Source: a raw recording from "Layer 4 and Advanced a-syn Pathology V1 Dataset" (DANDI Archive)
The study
Alpha-synuclein preformed fibrils, which seed Lewy-like aggregates, were injected into mouse primary visual cortex (V1), and neuronal calcium was imaged there in vivo: layer 4 in Scnn1a-Cre:GCaMP8s mice at 3-6 months, and advanced pathology in Thy1-jRGECO1a mice at 11-13 months.

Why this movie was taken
It is one of many raw recordings, not chosen for what it shows, and may be uneventful. It is a spontaneous activity run in live Scnn1a-Cre:GCaMP8s mouse 1152, 4 months after injection; the file does not say whether fibrils or control. Two-photon imaging of GCaMP8s, mainly in layer 4 excitatory neurons; it brightens when they fire and does not label aggregates. Left: fluorescence, fixed contrast. Right: dF/F in the same field against each pixel's 30th percentile, black 0% to white +116%; fine speckle is noise, embossed edges are tissue motion. The clip covers 0-59.6 s in 150 frames, about 0.4 s apart, each averaging 4 raw frames (raw 410-1009 of 3000, 10 Hz), so faster events are blurred. Frames were rigidly aligned (up to 2 px), smoothed and downsized; bleaching is uncorrected. No scale; the view may be rotated or mirrored.

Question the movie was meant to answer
What spontaneous activity, if any, do the labelled V1 neurons show, and how is it distributed across cells and time?

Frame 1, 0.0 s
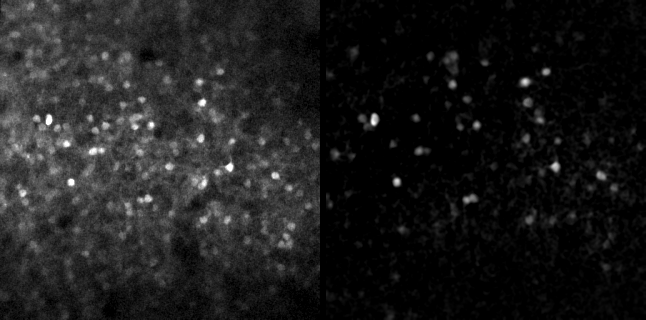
The labelled cells are mainly layer 4 excitatory neurons of mouse primary visual cortex, which receive visual input from the thalamus, excite one another and relay signals to layer 2/3. When a neuron spikes, calcium enters through voltage-gated channels and binds GCaMP8s, which brightens within tens of milliseconds and fades over a few hundred, so at 0.4 s per frame each signal reflects a burst or summed spikes rather than single action potentials. Without a visual stimulus, firing is driven by ongoing thalamic and recurrent cortical input, shaped by inhibition and arousal. The run asks how that activity is shared among cells; alpha-synuclein aggregates might alter it, but the label does not show them and this animal's treatment is not stated.

At this moment the network is already active, but unevenly. Dozens of somata rise above their own baselines in dF/F, a handful strongly and most modestly, while many cells visible in fluorescence stay dark, so brightness at rest is not the same as firing. The active cells are scattered, with a few adjacent pairs, among silent neighbours. This could be a sparse ensemble or the tail of a shared event that began earlier; one frame cannot separate these, and uncorrected bleaching may add slightly to early signals.

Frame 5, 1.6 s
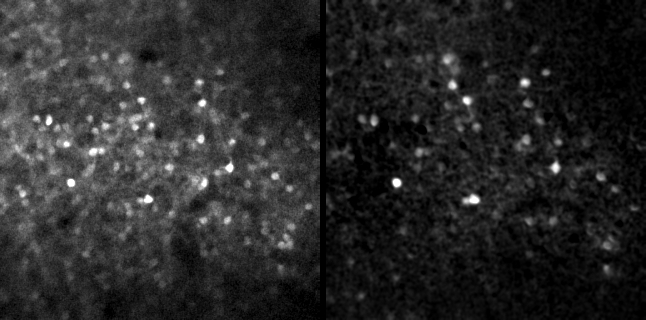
The network is moving from scattered activity towards a more shared state, with individual neurons following different time courses. One strongly active soma climbs from the start and stays high. One member of an adjacent pair joins it by about 0.8 s, and another cell brightens mainly between 1.2 and 1.6 s. Meanwhile the elongated bright soma, perhaps two touching cells, fades over more than a second. That is slow for GCaMP8s, so its firing is probably tapering off rather than having stopped. These staggered rises argue against a simple decaying tail of one earlier event, and bleaching cannot produce them.

From about 1.2 s the tissue between somata also brightens in dF/F across much of the field. This probably reflects calcium in many fine dendrites and axons plus out-of-focus cells, as thalamic or recurrent drive or arousal rises, although a small focal shift could contribute. Most somata are still not strongly active, so any shared input has not recruited them equally.

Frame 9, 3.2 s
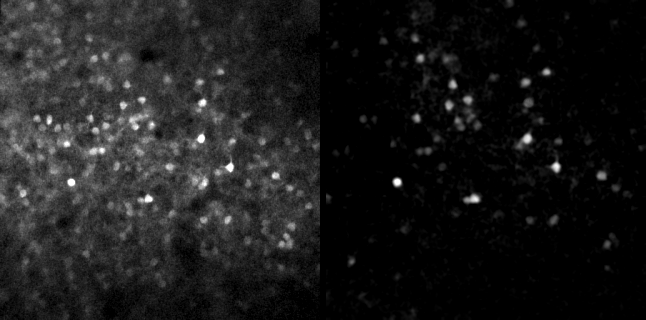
The shared activity is receding while a small set of neurons keeps firing and its membership changes. The tissue between somata is most active around 2.0 s, then falls back close to its own baseline by 3.2 s, so calcium in the many fine processes and out-of-focus cells probably dropped as the common drive waned. A small focal shift remains possible, but it would not easily explain why individual cells move in opposite directions.

As the background falls, several somata rise. One within the most active cluster and another beside it build from about 2.0-2.4 s to 2.8 s and stay up, and a cell further away strengthens over the whole interval. Meanwhile some earlier participants dim, and the persistently active soma stays high. Elevations lasting over a second outlast a single GCaMP8s decay, implying repeated spiking. Faint tissue signal lingers around the cluster, perhaps from local recurrent excitation or shared thalamic input, which these frames cannot distinguish.

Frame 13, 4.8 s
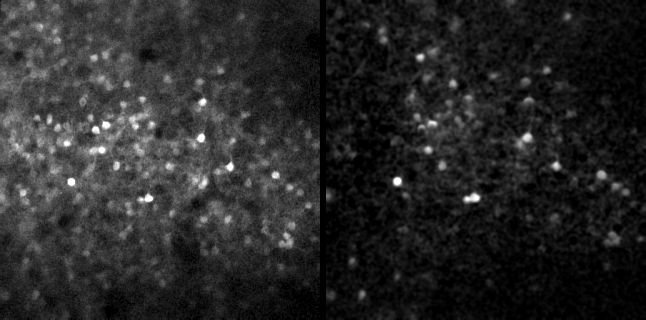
The ensemble from the last interval winds down before a second field-wide rise. Until 4.0 s, the central cluster's somata dim together over about a second, and the soma with the visible process eases after 3.6 s. Their firing is probably tapering off, while the persistently active soma stays high.

At 4.4 s, signal between the somata climbs by about a tenth across the field within one frame and holds to 4.8 s. Several cells become bright-edged crescents, including two neighbours that brighten in raw fluorescence, so the tissue has moved and their firing is uncertain. A small sideways shift redraws cell edges but cannot lift the whole field, so shared calcium in fine processes is the likelier source, although a depth shift remains possible. Neuropil signal in V1 is known to be coherent over at least 200 µm [PMC5519560]. Single cells recover too: one member of an adjacent pair brightens as a compact spot while its partner does not, and the two-part elongated source is bright again by 4.8 s. If the mouse moved, arousal could link brain motion to extra cortical drive, but behaviour is not shown.

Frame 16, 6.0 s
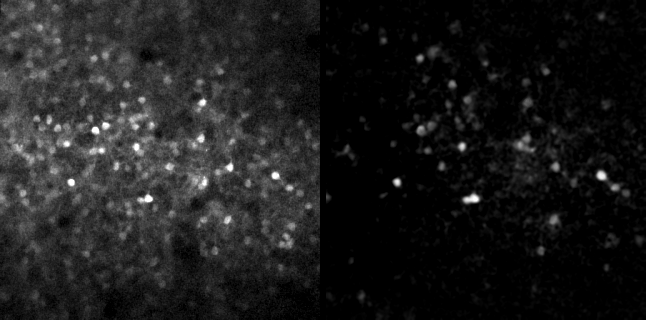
The network settles back to a sparse state as firing passes between individual neurons. Signal between somata stays high at 5.2 s and drops to near baseline by 6.0 s, whereas the crescents have already filled out into round somata at 5.2 s. The diffuse rise therefore outlasted the visible displacement, which favours shared calcium in fine processes over sideways motion, although a depth shift is not excluded. Both crescent neighbours keep full profiles, one more brightly, so real activity there is now more likely.

Against this falling background, a soma that was quiet at 4.8 s appears by 5.2 s and holds a plateau from about 5.6 s, as expected from a burst that continues. A cell toward the flank of the active group climbs until 5.6 s, its neighbour more gradually, and another below them brightens. Meanwhile the long-active soma finally dims and a strong cell in the central cluster fades, so their firing is probably slowing; the two-part source stays high. These opposing trends point to cell-specific input and recurrent drive on top of the shared one.

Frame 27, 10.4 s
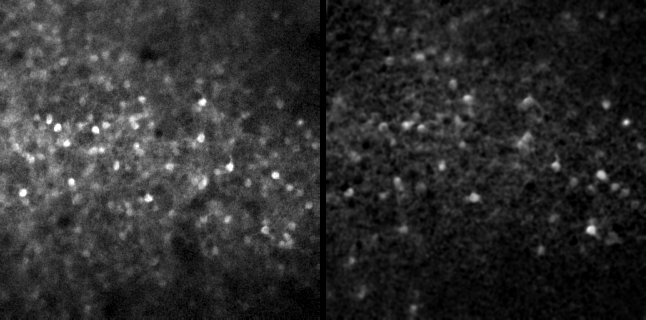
The network stays sparse for most of this interval, with activity passing among neurons on separate time courses, before a field-wide rise in the last frame. A triangular soma that was quiet at 6.8 s is bright by 7.6 s and fades over the next two seconds, probably after a short burst. One neuron strengthens to a peak near 7.6-8.0 s and then declines, while another below it builds until 9.6 s, suggesting sustained or repeated firing. The long-active soma and the two-part source keep dimming, so their firing is probably slowing.

Signal between somata rises at 6.8 s and is gone by 8.0 s while somata stay round, so shared calcium in fine processes is the likely source. At 10.4 s it jumps by about 12% across the field. Crescents and dark pits show that the tissue moved, yet sideways motion alone cannot brighten the whole field, so shared drive, a depth shift or both are plausible. Two cells on the far flank now stand out. One was already bright at 10.0 s, before the distortion, so firing is likely; the other appears only at 10.4 s and may have moved into focus.

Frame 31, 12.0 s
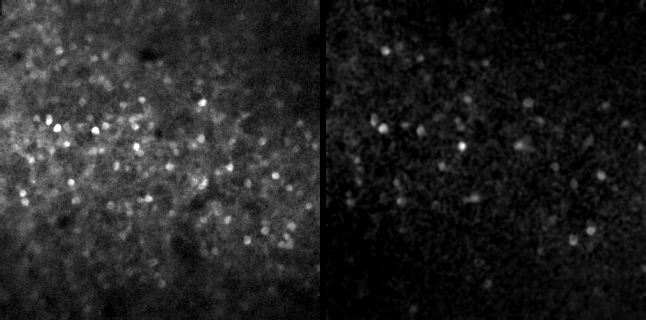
The network holds its shared rise for about a second, then moves back towards sparse firing with a few neurons taking over. Signal between the somata stays near its peak until 11.2 s and roughly halves by 12.0 s. Somata regain round outlines at 11.2 s while that signal is still high, so the visible displacement did not create it. Shared input to fine processes is more likely, though a depth shift remains possible.

Two onsets are convincing. One soma, inconspicuous in dF/F at 10.8 s, is bright by 11.2 s, strengthens by 11.6 s and stays high, implying a burst with continued spiking. On the far flank, a compact soma switches on at 11.2 s, after outlines recover, peaks at 11.6 s and eases. One member of an adjacent pair holds a steady signal while its neighbour rises and stays weaker, suggesting cell-specific input. By 12.0 s two more somata rise against the darkening background, whereas several earlier participants dim.

Of the two far-flank cells that stood out at 10.4 s, one fades over about a second while the other weakens but persists, which favours continued firing in that one.

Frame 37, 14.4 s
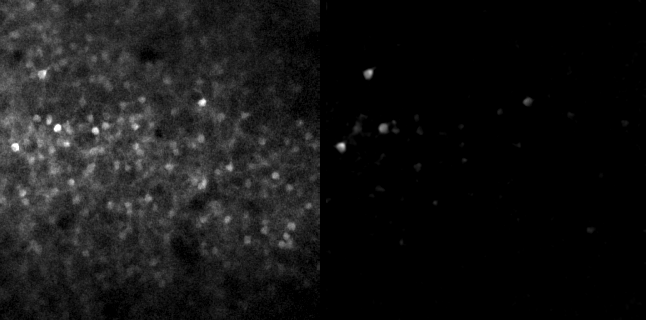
The network shuts down almost everywhere, and two neurons switch on almost together as the fall deepens. From 12.0 to 13.2 s the recent ensemble falls towards baseline together. The soma that came on at 11.2 s loses most of its signal by 12.8 s, consistent with its burst ending and GCaMP8s clearing. Signal between somata reaches baseline by 12.8 s and then sinks to about 12% below it by 14.4 s, in raw fluorescence and across the field. Such a shared decline suggests withdrawal of a common drive, perhaps with active inhibition, although a depth shift could add to it.

At 14.0 s two somata that were inconspicuous at 13.6 s appear well apart, and both strengthen by 14.4 s, in raw fluorescence too, as expected from bursts. One shows the base of a process. Tissue displacement distorts cell outlines at 14.0 s, so a change in focus may contribute, but familiar cells remain in place and firing is more likely. The stronger member of the adjacent pair also stays elevated. Shared input to a small subset or chance coincidence could explain the timing.

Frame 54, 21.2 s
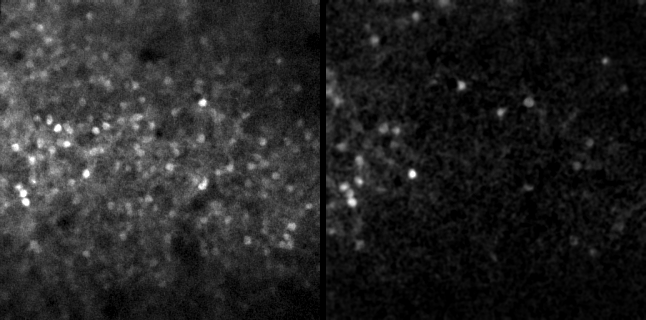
The network falls into a deep lull, then switches back on and rebuilds with firing concentrated in a local group on one flank. From 15.2 to 16.4 s almost no soma is active and signal between somata sits flat, about 18% below its baseline. It then recovers within 0.8 s across the field. This flat trough and quick end suggest a shared drive withdrawn and restored, although a depth shift could contribute. The two neurons that came on at 14.0 s fade over about two seconds, supporting brief bursts.

By 16.8 s a different flank neuron is active, and its close neighbours join over seconds: a second is strong by 18.8 s, and a third dominates by 21.2 s. That is far slower than synaptic transmission, so building local recurrent activity or shared drive is more plausible than a direct relay. One of the two earlier neurons reactivates around 18.4-20.0 s, then eases. Farther into the field, a soma appears by 20.0 s and becomes the strongest by 21.2 s, in raw fluorescence too, probably from sustained spiking. Tissue signal rises again from 20.8 s, mainly around the flank group. The tissue has shifted, so altered focus may contribute, especially for a newly visible soma beside a dark pit.

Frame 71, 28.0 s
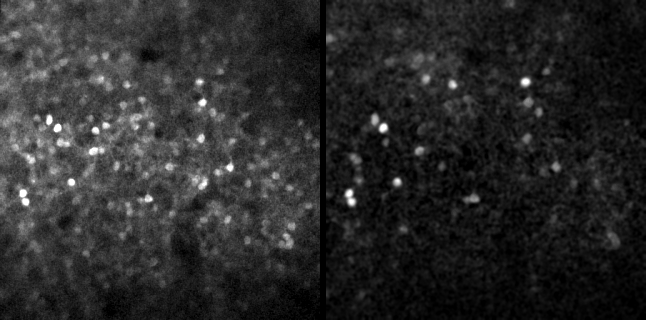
The network switches ensembles within about a second, from the earlier flank group to a wider set of neurons that fire for seconds. Between 21.6 and 23.2 s some twenty somata brighten while over a dozen dim. Newcomers include the soma that was persistently active at the start and a loose column of central somata, also active then, so a former ensemble may be returning. The strongest soma at 21.2 s loses half its signal by 23.6 s, consistent with its firing slowing. Embossed tissue texture at 22.4 s signals movement, so refocusing may contribute, but the top column soma keeps strengthening well after the texture clears, which supports firing.

Later changes are clearer because nearby cells hold their positions. In a trio on the flank, one neuron leads at 23.6 s, the next dominates by 24.8 s and the third joins by 25.6 s while the first declines. Such slow, staggered recruitment suggests drifting shared or recurrent drive with cell-specific responses. A lower flank pair, dimmed at 22.4-23.6 s, recovers and remains strong, implying renewed spiking. By 28.0 s the soma bearing a process fades as another neuron strengthens, so activity is still turning over.

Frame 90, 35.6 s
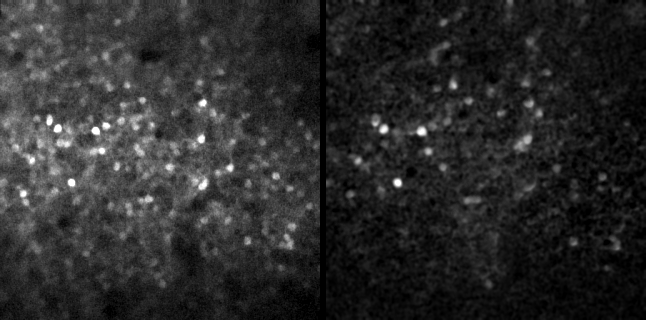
The network keeps replacing its active members while a raised shared signal climbs to a peak. Signal between somata stays about a tenth above baseline and reaches about 18% at 34.8-35.2 s across the field before easing, which suggests growing common drive, although movement accompanies it. The lower flank pair, strong until 29.2 s, dims together by 32.0 s, suggesting they lost a shared input. In the other flank pair, the upper neuron fades by 32.0 s while its partner stays bright, so proximity does not fix their timing. A neuron below them strengthens between 29.2 and 30.4 s and remains high, which at GCaMP8s decay rates implies repeated spiking.

In the central column, the top soma's burst wanes as a lower one peaks near 29.2 s. The process-bearing soma reactivates by 32.0 s and loses about half its signal by 35.6 s. A central neuron, weak at 32.0 s, is strong by 33.2 s in raw fluorescence too and persists, probably through continued firing.

The upper pair member returns as a ring, building from 34.8 to 35.6 s. That gradual rise suits renewed firing around its sensor-poor nucleus, but dark pits and smeared outlines show tissue movement, so refocusing may contribute.

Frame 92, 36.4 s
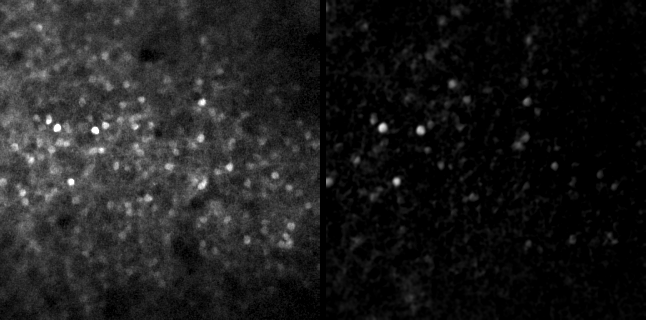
The network shuts down over about a second, leaving a few persistently active neurons as the diffuse signal around them collapses. Signal between somata falls from about 13% above baseline to baseline by 36.4 s, most visibly on the far flank first and then across the field, and many somata fall with it. A shared drive is probably being withdrawn. Outlines also become more compact, so the tissue is moving, but a sideways shift would not dim the whole field, and any depth shift cannot be separated here.

Three neurons stand out against this fall: the partner in the flank pair, the cell below it and the central neuron. All ease but stay elevated, so their signal does not depend on the diffuse rise and probably reflects continued spiking. The pair's upper member shrinks to a faint spot, as a brief burst would when it decays, although refocusing would look similar.

A soma at the field's edge appears by 36.0 s and persists while neighbours hold position, so it may have begun firing, but a depth shift remains possible.

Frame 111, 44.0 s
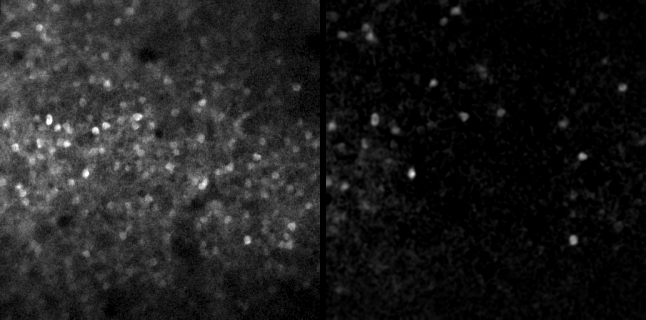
The network passes through a near-silent phase, then restarts with a different set of neurons. The three persistent neurons fade over several seconds and are near baseline by about 40.0 s. That is slower than GCaMP8s clearing, so their spiking probably tapered off. Signal between somata sinks to about 15% below baseline and stays flat from 37.6 to 38.8 s, then recovers most of that in a single frame at 39.2 s across the field. This suggests a shared drive withdrawn and restored, although a focal shift could add to it.

In the same step several scattered somata brighten together, and more follow. By 40.0 s two previously inconspicuous somata stand out well apart. One lies close to a neuron that has just faded, was also strong at 20-22 s, and strengthens through 41.6 s; both remain elevated to 44.0 s, implying repeated spiking. Diffuse signal then rises around the flank group, perhaps from fine processes. By 42.4 s recruitment includes the far side, where somata peak and slowly dim, so after the common restart the handover is spread over seconds.

The pair's upper member returns as a ring at 44.0 s while most neighbours stay compact, so it is probably firing.

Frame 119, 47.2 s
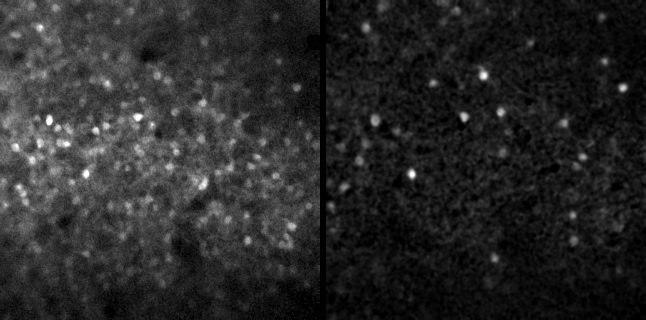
The network adds a central group to the ensemble from the last handover, so activity broadens rather than turning over completely. One neuron begins as a faint, soft patch at 44.0 s, strengthens by 45.2 s and becomes a compact soma that stays bright to 47.2 s, in raw fluorescence too. The slow build suggests mounting repeated spiking, though refocusing could have sharpened its outline. Another nearby jumps between 44.4 and 45.2 s, then eases but stays elevated, as expected from a burst followed by weaker firing. A third, weak at 44.4 s, recovers from 45.6 s. These offsets of about a second suggest slowly changing shared or recurrent drive.

The strong flank neuron stays high throughout, implying continued spiking, while one far-side soma dims as another strengthens. The pair's upper member dips at 45.2 s, then fills out and persists, further favouring firing.

At 47.2 s signal between somata rises by about 8% field-wide in one frame. Scattered dark pits point to some displacement, but that alone would not brighten the whole field, so shared input to fine processes probably contributes.

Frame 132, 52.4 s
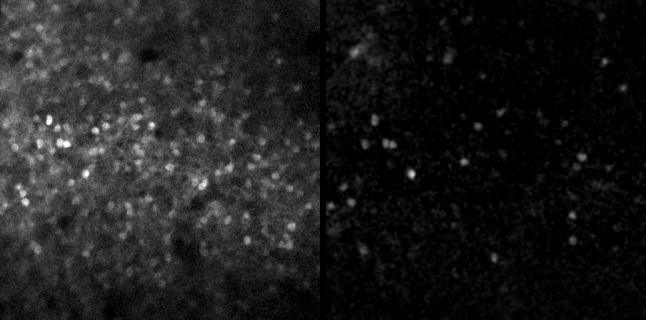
The central group added at 44-47 s loses its drive, and firing contracts to weaker, staggered activity among flank neurons. Two central somata decline over several seconds, one with a partial rebound at 49.6 s, and are at or near baseline by 52.4 s, so their spiking probably tapered off. A far-side soma fades later, while another central cell appears by 48.8 s and persists.

On the flank, one neuron strengthens to a peak near 48.8-49.6 s, then drops sharply by 50.8 s as a cell just below it brightens, in raw fluorescence too. That cell weakens until it matches its touching neighbour. The long-active flank neuron loses about a third of its signal around 50.4-50.8 s and recovers by 51.6 s, which suggests slowed rather than stopped spiking. Such exchanges could reflect local competition through inhibition, or merely independent inputs.

Signal between somata rises briefly at 49.6 s, with dark pits suggesting movement, then is near baseline by 52.4 s. A soft patch remains at the upper flank, perhaps neurites or an out-of-focus cell.

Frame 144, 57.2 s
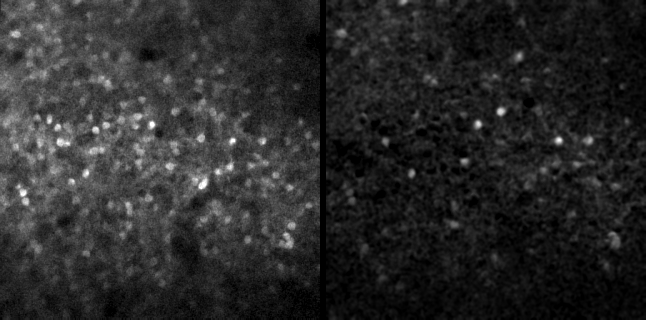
The network shifts from the fading flank ensemble to a small central group that builds over seconds. The touching flank neighbours weaken by 54.0-54.8 s. The long-active flank neuron stays strong until 54.0 s, dips, partly recovers by 56.4 s and then eases, but still keeps roughly two thirds of its signal at 57.2 s, so its spiking is probably slowing unevenly rather than ending.

Two nearby central neurons, weak to moderate at 52.4 s, strengthen on different schedules: the upper climbs from 55.2 to 56.4 s, and the lower brightens mainly by 57.2 s. This fits slowly growing shared or recurrent drive. Farther along, a neuron inconspicuous at 55.6 s is the strongest by 56.4 s, in raw fluorescence too, then eases, as expected from a burst. Another cell beside it is active by 57.2 s.

Embossed outlines at 55.6 s and dark pits at 57.2 s indicate displacement. The crescent on the bright elongated soma is therefore doubtful as firing. The field-wide rise at 57.2 s coincides with movement but is too uniform for a sideways shift, so shared input or a depth change may underlie it; the compact central somata are more convincing.

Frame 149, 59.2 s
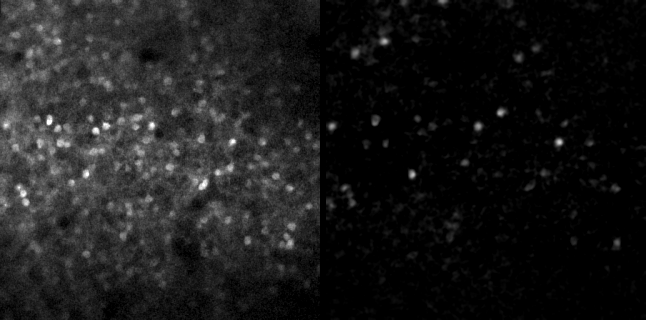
The network ends the clip in a sparse state, with the central ensemble still firing and a few neurons joining on the flank. The two central neurons and the strong cell farther along stay bright throughout, implying repeated spiking, whereas that cell's neighbour dims within about a second, as expected after a brief burst. Another soma holds its signal and is brighter by 59.2 s.

In the upper flank, one neuron strengthens by 58.0 s, briefly with a process-like streak, and a nearby cell flickers before brightening by 58.8 s. A soma at the edge appears at 58.8 s and persists, so firing is likely, though it could have moved into focus. Crescents at 58.8 s mark displacement and largely fade by 59.2 s. Signal between somata falls by about 12% in the same frame, which a sideways shift cannot explain; waning shared input is likely, or a depth change.

Over this minute, activity passed among small groups drawn largely from two recurring sets, one active at 0-12 and 23-36 s, the other at 17-22 s and after 39 s, with field-wide pauses near 16 and 38 s and no whole-population burst. Nothing here links that pattern to alpha-synuclein.

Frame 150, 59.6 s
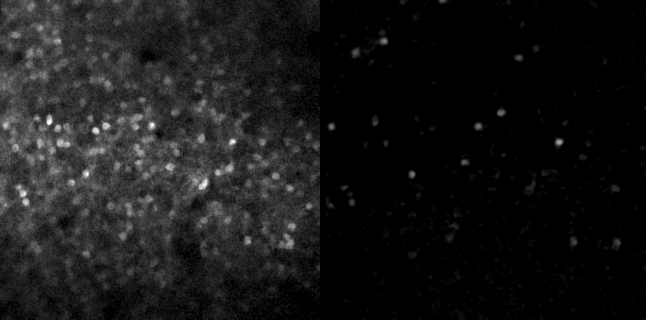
The network keeps its small active ensemble through the last 0.4 s while weaker activity around it drops away. The signal between somata, already low, falls further, and faint central cells sink almost to baseline. The two central neurons and most upper-flank cells dim but keep their positions and compact outlines. GCaMP8s can lose part of its signal in this time if spiking pauses, so a brief dip in shared drive is plausible. However, the step is small and nearly field-wide, so less overlying neuropil signal or a slight focal shift could also produce it.

Not every cell follows the decline. The strong neuron farther along stays bright, probably through continued spiking. One far-flank soma, faint at 59.2 s, fills out at 59.6 s against the darkening background, suggesting cell-specific input, though one frame cannot exclude refocusing. Whether the ensemble is ending or only pausing is left open.

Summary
Layer 4 excitatory neurons combine thalamic input with recurrent excitation and inhibition. Their spikes admit calcium, which GCaMP8s reports. Over this minute, activity passed among small groups drawn largely from two recurring sets. Scattered neurons were active from 0 to 12 s, with members changing over seconds. Most then fell together, two separated neurons fired at 14.0 s, and the network lay almost silent at 15.2-16.4 s. It restarted within 0.8 s, and a flank group built up to 21 s. At about 22-23 s activity switched within a second to a wider set that included many of the opening neurons and held until a second shutdown at 36-37 s. After near-silence at 37.6-38.8 s it restarted within one frame with different neurons, a central group joined at 44-47 s and waned by 52.4 s, and another central ensemble followed from about 55 s. Staggered onsets within each phase imply cell-specific input, while the shutdowns and restarts imply a drive shared across the field, since signal between somata fell and recovered everywhere together.

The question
The movie largely answers it. Spontaneous activity is clear, sparse and uneven: of 114 tracked somata a median of 9, and at most 19, exceed half again their baseline in any frame. Active cells are scattered, with some local pairs and groups, and many stay elevated for seconds. On top lies a strong shared modulation: signal between somata ranges from about 18% below to 18% above its baseline almost uniformly, and nearly all somata go quiet in the two lulls. No whole-population burst appears. Displacement (4.4, 10.4, 35.6, 57.2 s) leaves some single-cell onsets doubtful, but sideways shifts cannot produce the field-wide rises, which survive realignment; depth shifts remain possible. Spike counts and fast synchrony are unresolved at 0.4 s. Behaviour and treatment are unstated, so nothing can be attributed to alpha-synuclein.

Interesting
First, two sets of neurons appear to alternate. The pattern at 0-12 s resembles that at 23-36 s (correlation across cells 0.55), and 17-22 s resembles the period after 40 s (0.47), both above chance, while 0-12 s opposes both 17-22 s and the later period. Stable ensembles recur in layer 2/3 of awake visual cortex [PMC8376248], but the switch near 22 s comes with tissue movement, so a change of focal plane could mimic or sharpen it. Confidence is moderate. Traces across all 3000 frames, with depth checked on a reference stack, would test it.

Second, a lower flank pair is strong together at 28.0 s and dims together by 32.0 s (correlation about 0.8 over 24-36 s), while another adjacent pair separates. Shared input or coupling could be selective even between neighbours. Confidence is moderate for the timing and low for the cause. Neuropil-subtracted correlations against distance, then single-cell optogenetic stimulation, would help.

Third, the sharpest field-wide rises come with slightly more movement than chance, whereas the falls do not. Arousal depolarises and then hyperpolarises V1 in other work [PMC5883328], so movement-related arousal may drive the restarts. Confidence is moderate that the signal is neural and low that arousal causes it. Running and pupil recordings with a calcium-insensitive second fluorophore would separate drive from depth motion.

